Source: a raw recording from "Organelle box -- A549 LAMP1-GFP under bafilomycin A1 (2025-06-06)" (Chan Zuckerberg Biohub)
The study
Live A549 human lung adenocarcinoma cells, with LAMP1 (a lysosome marker) endogenously tagged with GFP, were given bafilomycin A1 (5 or 50 nM), which blocks lysosomal acidification, or the vehicle DMSO. Imaging on a spinning-disk confocal began about 3 h or 20 h after treatment. Nine fields were filmed per condition.

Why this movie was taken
It is one field of many in a systematic collection, not chosen for what it shows, and may be uneventful. The cells are uninfected (well 05) and received 5 nM bafilomycin 3 h before the first frame, so there is no pre-treatment frame. Top left: LAMP1-GFP. Top right: brightfield, one plane. Bottom left: nuclear stain. Bottom right: merge, GFP green and nuclei magenta. Only 4 frames, at 3, 4.65, 5.65 and 6.65 h after treatment; cells can move, divide or detach unseen between them. Scale 0.349 µm per pixel. GFP is a maximum projection that may not span the full cell depth. Fluorescence is shown with gamma 0.7 and fixed contrast; the brightest parts can saturate. Bleaching, drift and focus are not corrected. Same-well fields may overlap and are not independent replicates.

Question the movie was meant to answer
Do the amount, size or distribution of LAMP1-GFP signal, or the appearance of the cells, change between 3 and 6.65 h after 5 nM bafilomycin, and if so how?

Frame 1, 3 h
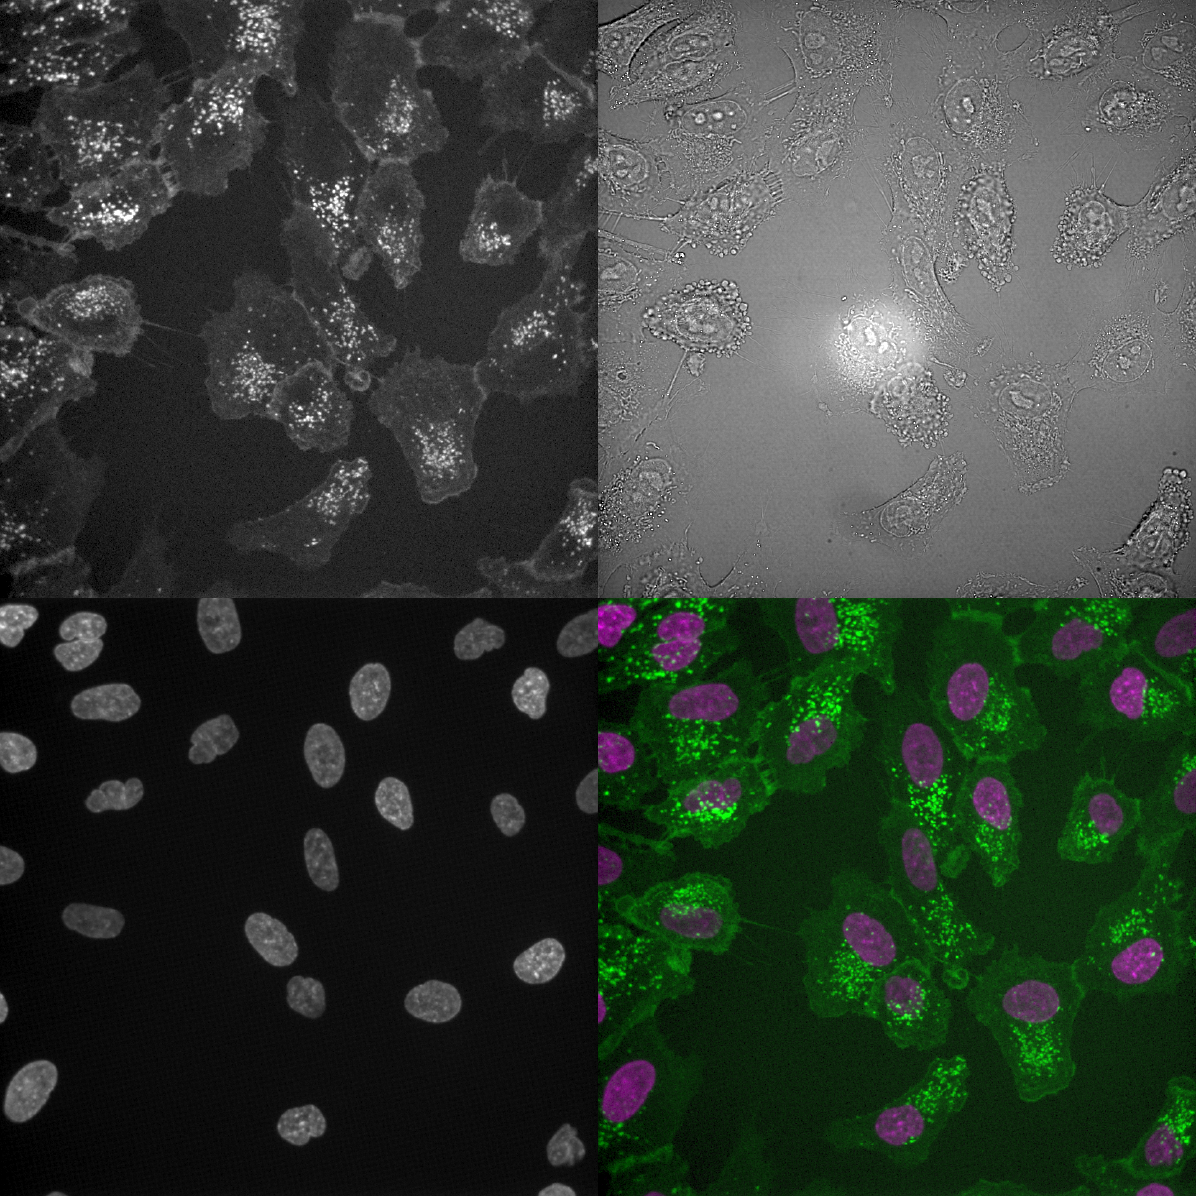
These A549 lung carcinoma cells carry GFP on LAMP1, a heavily glycosylated protein of the late endosome and lysosome membrane, so the marker shows where those membranes are but not how acidic they are. Normally the V-ATPase pumps protons into the lysosome, activating its hydrolases, while kinesin and dynein move lysosomes outward and inward along microtubules. Bafilomycin blocks the pump. In other cells lysosomal stress can raise LAMP1 levels [PMC3973706], and 5 nM is enough to block autophagic clearance in liver cancer cells [PMC5109251]; whether it changes LAMP1 here is what the series tests.

At 3 h, the cells are spread and attached, and each holds many separate LAMP1 puncta, densest on one side of the nucleus, probably around the microtubule-organising centre, with a few scattered toward the periphery. Vehicle-treated cells at the same age show the same juxtanuclear puncta. No large hollow LAMP1 rings stand out inside the cells; the one clear ring, beside the central pair, is a stalked surface bulb in brightfield. Fainter LAMP1 outlines cell margins and thin projections, consistent with a plasma-membrane pool delivered by secretion or lysosome exocytosis. Several cells, often the more compact ones, are crowded with blebs at their edges. Such blebbing also occurs in vehicle-treated cells of another well, so it need not be a drug effect. Some nuclei are lobed or deeply notched, but none shows mitotic or clearly fragmented, condensed chromatin.

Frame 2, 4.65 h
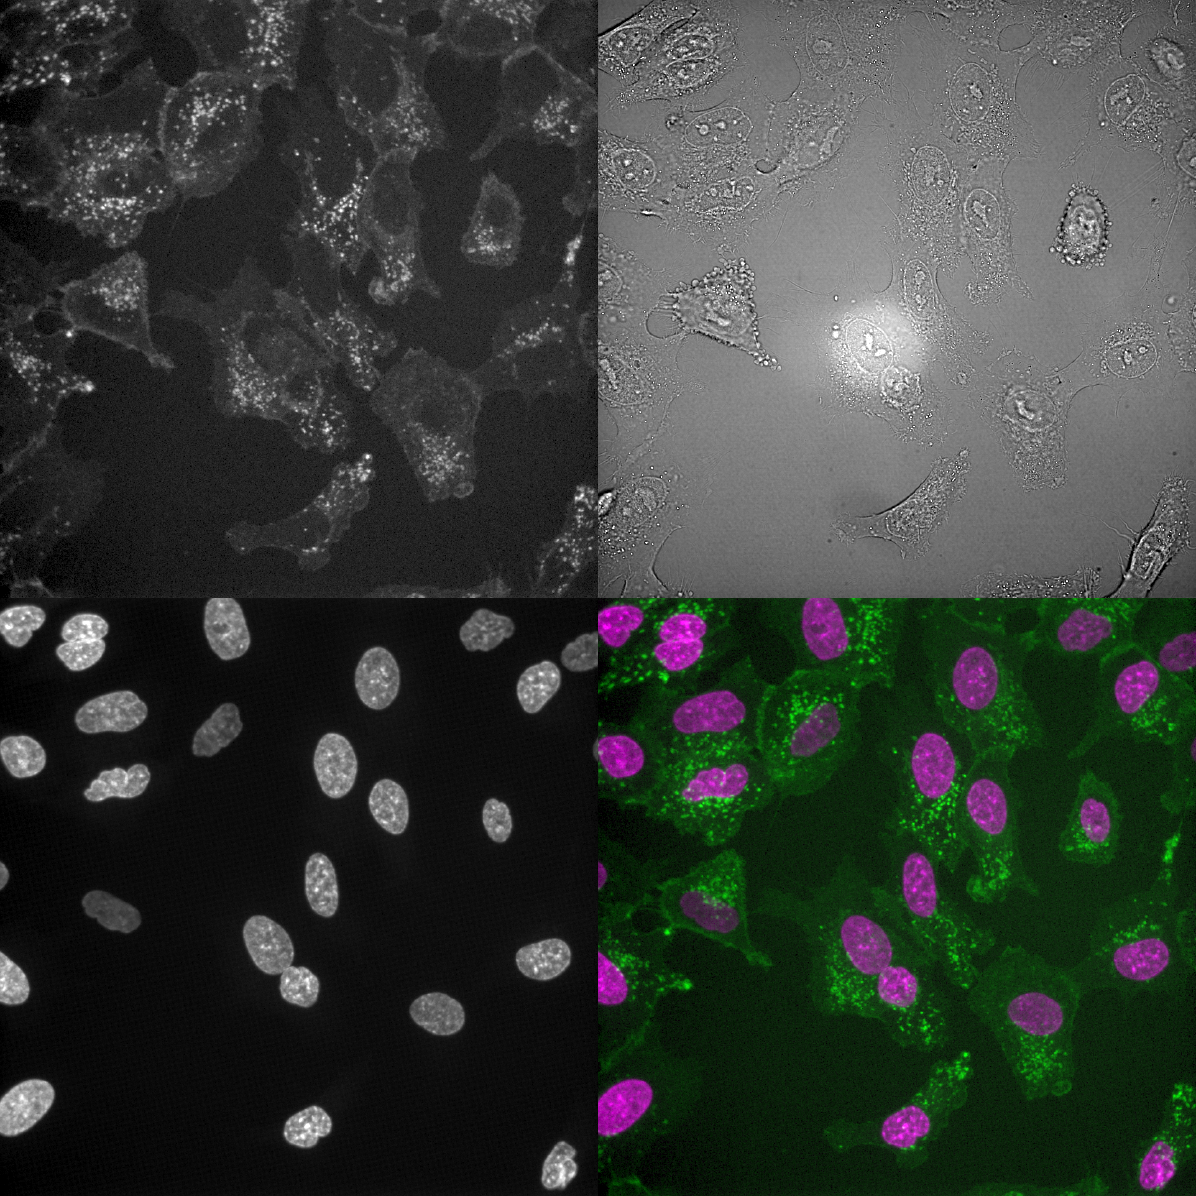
Several of the blebbed cells have flattened and stopped blebbing. A single bleb usually lasts only a minute or two, ending when an actin cortex reforms beneath its membrane [PMC4632591], so what changed over 1.65 h is each cell's tendency to bleb. The small cell beside the large central one, the elongated cell above it and a compact cell near the upper right have lost most of their surface blebs, and some nuclei look broader, as expected when a spreading cell flattens its nucleus. Probably cortical tension eased. Vehicle-treated cells in another well also lost their blebs between the first two frames, so bafilomycin is not needed to explain this.

The response is not uniform. One blebbed cell has separated from the neighbour it touched at 3 h; it is now isolated, more compact, with a slightly smaller nucleus, and still blebs. Another is now triangular but still blebbed.

LAMP1 remains in discrete puncta of unchanged width, without large internal vacuoles; a ring at one cell's rear corner is a bulging patch of surface membrane. In a few cells puncta spread farther around the nucleus, probably through microtubule transport and cell flattening. Puncta are about 30% dimmer, but vehicle-treated cells dim equally, which points to bleaching rather than LAMP1 loss. Most nuclei stain more strongly, probably from continued dye uptake; a few stay dim, and none shows mitotic or fragmented chromatin.

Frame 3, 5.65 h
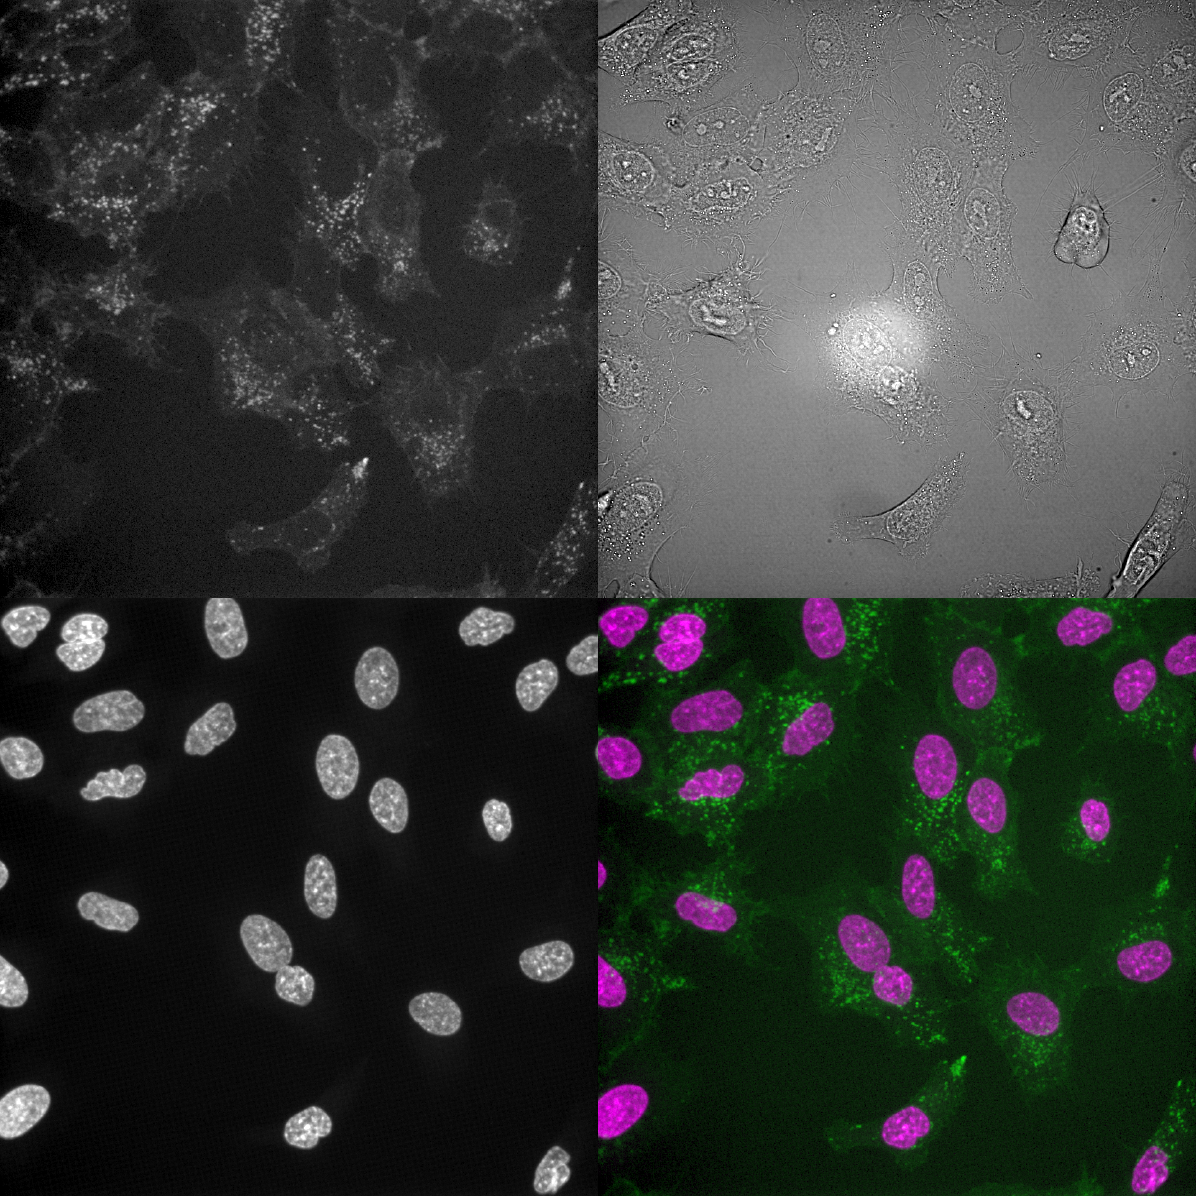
Blebbing has now subsided in the cells that lagged behind, but their edges have turned spiky rather than simply smooth. The triangular cell has replaced its fringe of blebs with thin projections, probably filopodia or retraction fibres, and many spread cells now bear similar ones. The isolated compact cell has lost its bead-like blebs but keeps two broad, smooth lobes and fine protrusions. Probably the cortex has re-attached to the membrane, with actin now building thin protrusions instead. This shows that blebbing can stop, not that the cells have recovered: in a vehicle-treated field of another well, cells passed from blebs to spikes and then mostly rounded up. Imaging or culture stress is therefore a plausible shared cause.

LAMP1 compartments remain small, separate puncta, mostly beside the nuclei, with no large hollow rings, so 5 nM bafilomycin has produced no obvious lysosome swelling here by 5.65 h. Their brightness is about half that at 3 h, as it is in vehicle-treated cells, so bleaching is the likelier cause than LAMP1 loss.

The two dimmest nuclei, including the triangular cell's, have caught up with their neighbours, supporting delayed dye uptake. Both belong to cells whose margins have only now turned spiky, so dye entry and the surface change may reflect one shift in cell state. No nucleus looks mitotic or fragmented.

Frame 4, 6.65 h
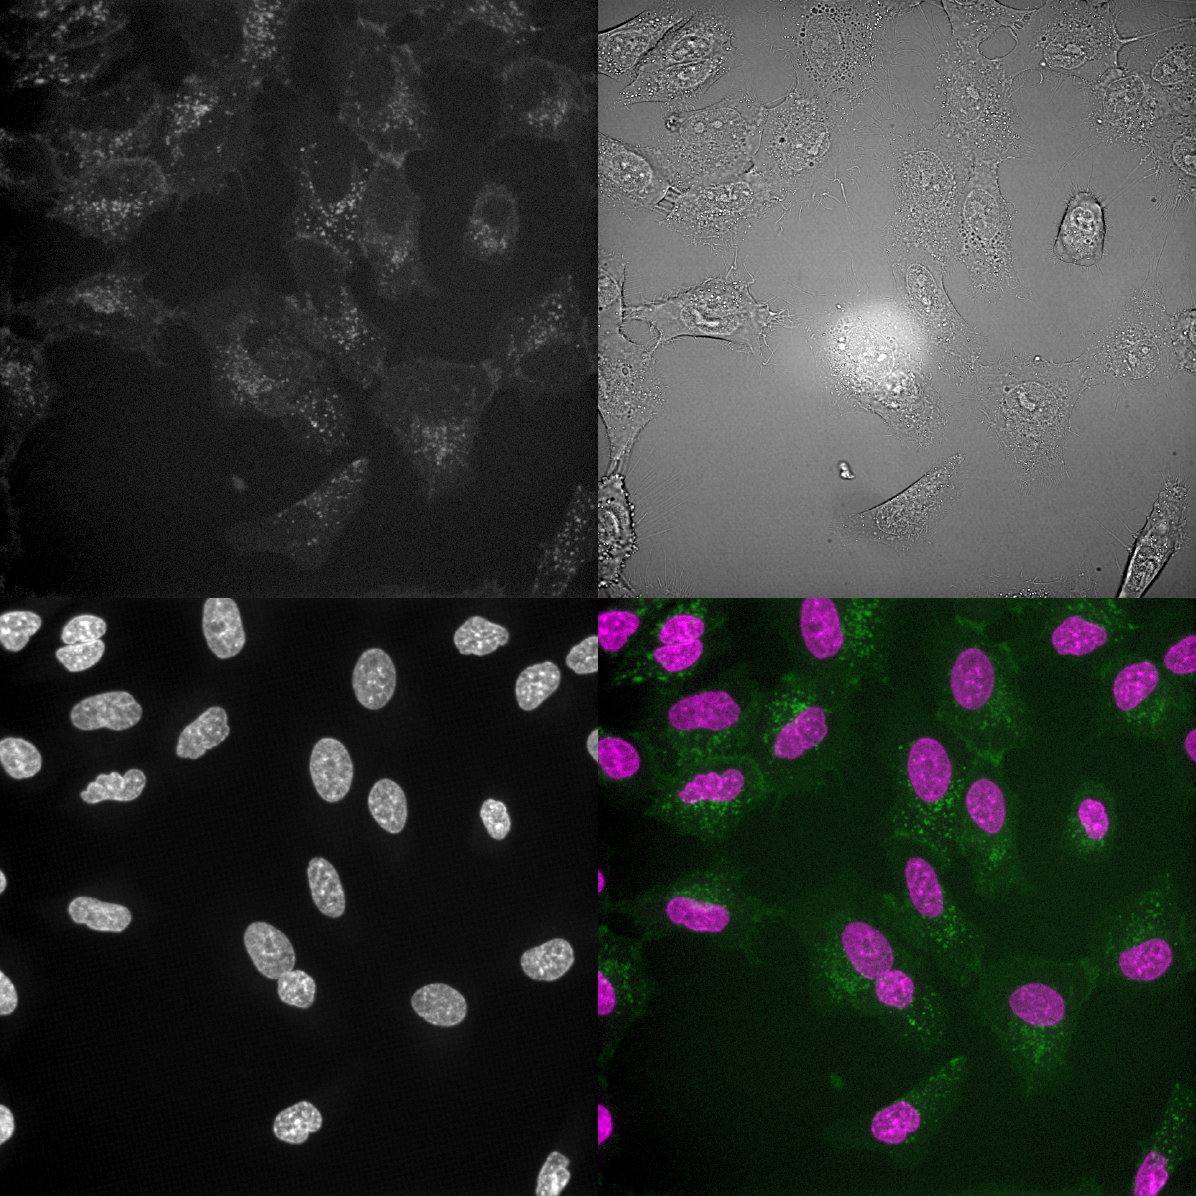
Many cells stay spread and some smooth their edges. The triangular cell has spread, with fewer spikes and longer arms toward its neighbours; the isolated compact cell has drawn in most of its broad lobes; and the large cell to the right of the central pair now has a broad, angular sheet reaching toward its neighbour, probably from actin-driven spreading. A cell at the lower left has instead contracted: its nucleus has shifted mostly out of view, its margin is beaded with blebs, and long retraction fibres radiate over ground it had covered. Contraction can therefore recur. Late rounding also occurs in some vehicle-treated cells, so it is not specific to bafilomycin.

A few spread cells now show distinct round vesicles around the nucleus in brightfield, up to about 2 µm across. They could be swollen endosomes, macropinosomes or lipid droplets. Other granules in the same cells keep their contrast, so focus alone is a weaker explanation, though not excluded. In the clearest cell they surround much of the nucleus while LAMP1 clusters on one side and outlines no matching rings. Similar vesicles occur in vehicle-treated cells of another well.

LAMP1 stays in small, mostly juxtanuclear puncta, now at roughly 36% of their 3 h brightness, close to the fall in vehicle-treated cells. The elongated cell's bright LAMP1 tip has dispersed or dimmed, while its opposite tail has broadened into a thin sheet.

Nuclei show no mitosis or fragmentation.

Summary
LAMP1-GFP marks late endosome and lysosome membranes, plus a fainter pool at the cell surface. Bafilomycin blocks the V-ATPase that acidifies these compartments, but LAMP1 reports location, not pH. At 3 h, the A549 cells were attached and held many small LAMP1 puncta, mostly beside the nucleus, while several compact cells had heavily blebbed margins. By 4.65 h, many of these cells had flattened and lost their blebs, and one had separated from its neighbour and become compact. By 5.65 h, a lagging triangular cell had exchanged blebs for thin spikes, and by 6.65 h it had spread into longer arms. Probably cortical tension fell and actin-driven protrusion resumed. One lower-left cell instead contracted and blebbed at 6.65 h, leaving retraction fibres. LAMP1 remained punctate and grew dimmer throughout, with early spreading around some nuclei as cells flattened. Nuclear stain rose, mostly by 5.65 h. No mitotic or fragmented nucleus was seen at the four times sampled.

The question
Partly answered. Cell appearance clearly changed: blebbing was common at 3 h, had largely subsided by 5.65 h and gave way to spiky, then flatter cells, with exceptions. LAMP1 puncta fell to about 36% of their 3 h brightness, but those in a vehicle-treated field of the same age fell to 41% and those in a 50 nM field to 31%, so bleaching or another shared imaging effect explains most of the fall and the amount of LAMP1 protein is unresolved. Apparent punctum width stayed near 0.9 µm in all four frames, as it stayed steady in the vehicle field; a general enlargement of 20% or more should have shown, but swelling below the resolution limit would not. Puncta stayed mostly juxtanuclear, and no large LAMP1 rings appeared inside cells. Bleb loss and spiky margins also occur in vehicle-treated cells, so nothing here is clearly due to 5 nM bafilomycin. These are single fields, without pre-treatment frames, so a modest drug effect is not excluded.

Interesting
Blebbing stopped in most affected cells, passing through a spiky stage in the triangular cell. It is tempting to call this recovery, but in a vehicle-treated field of another well the same sequence was followed by most cells rounding up and blebbing strongly. Blebs and spikes may be stages of a stress response to culture or light, and the late lower-left contraction could be an early case. The sequence is clear; its meaning is not. Unilluminated wells, and imaging every minute with actin and myosin reporters, would separate light, handling and drug.

Round vesicles became conspicuous around a few nuclei in brightfield at 6.65 h, without matching LAMP1 rings. They could be swollen early endosomes, macropinosomes or lipid droplets. Similar vesicles occur in vehicle-treated cells, so they are not specific to the drug, and a focus shift is not excluded. Brightfield z-stacks with EEA1, dextran and lipid-droplet dye would identify them.

Two nuclei, including the triangular cell's, stained late and then caught up, just as their cells' margins turned spiky. If the dye is a Hoechst type, the efflux pump ABCG2 can export it [PMC5381900], so failing efflux in a stressed cell could link the two; this is a guess from two cells. The nuclear rise occurs in vehicle too, with timing that differs between fields. Efflux inhibitors, and an energy reporter in the same cells, would test it.

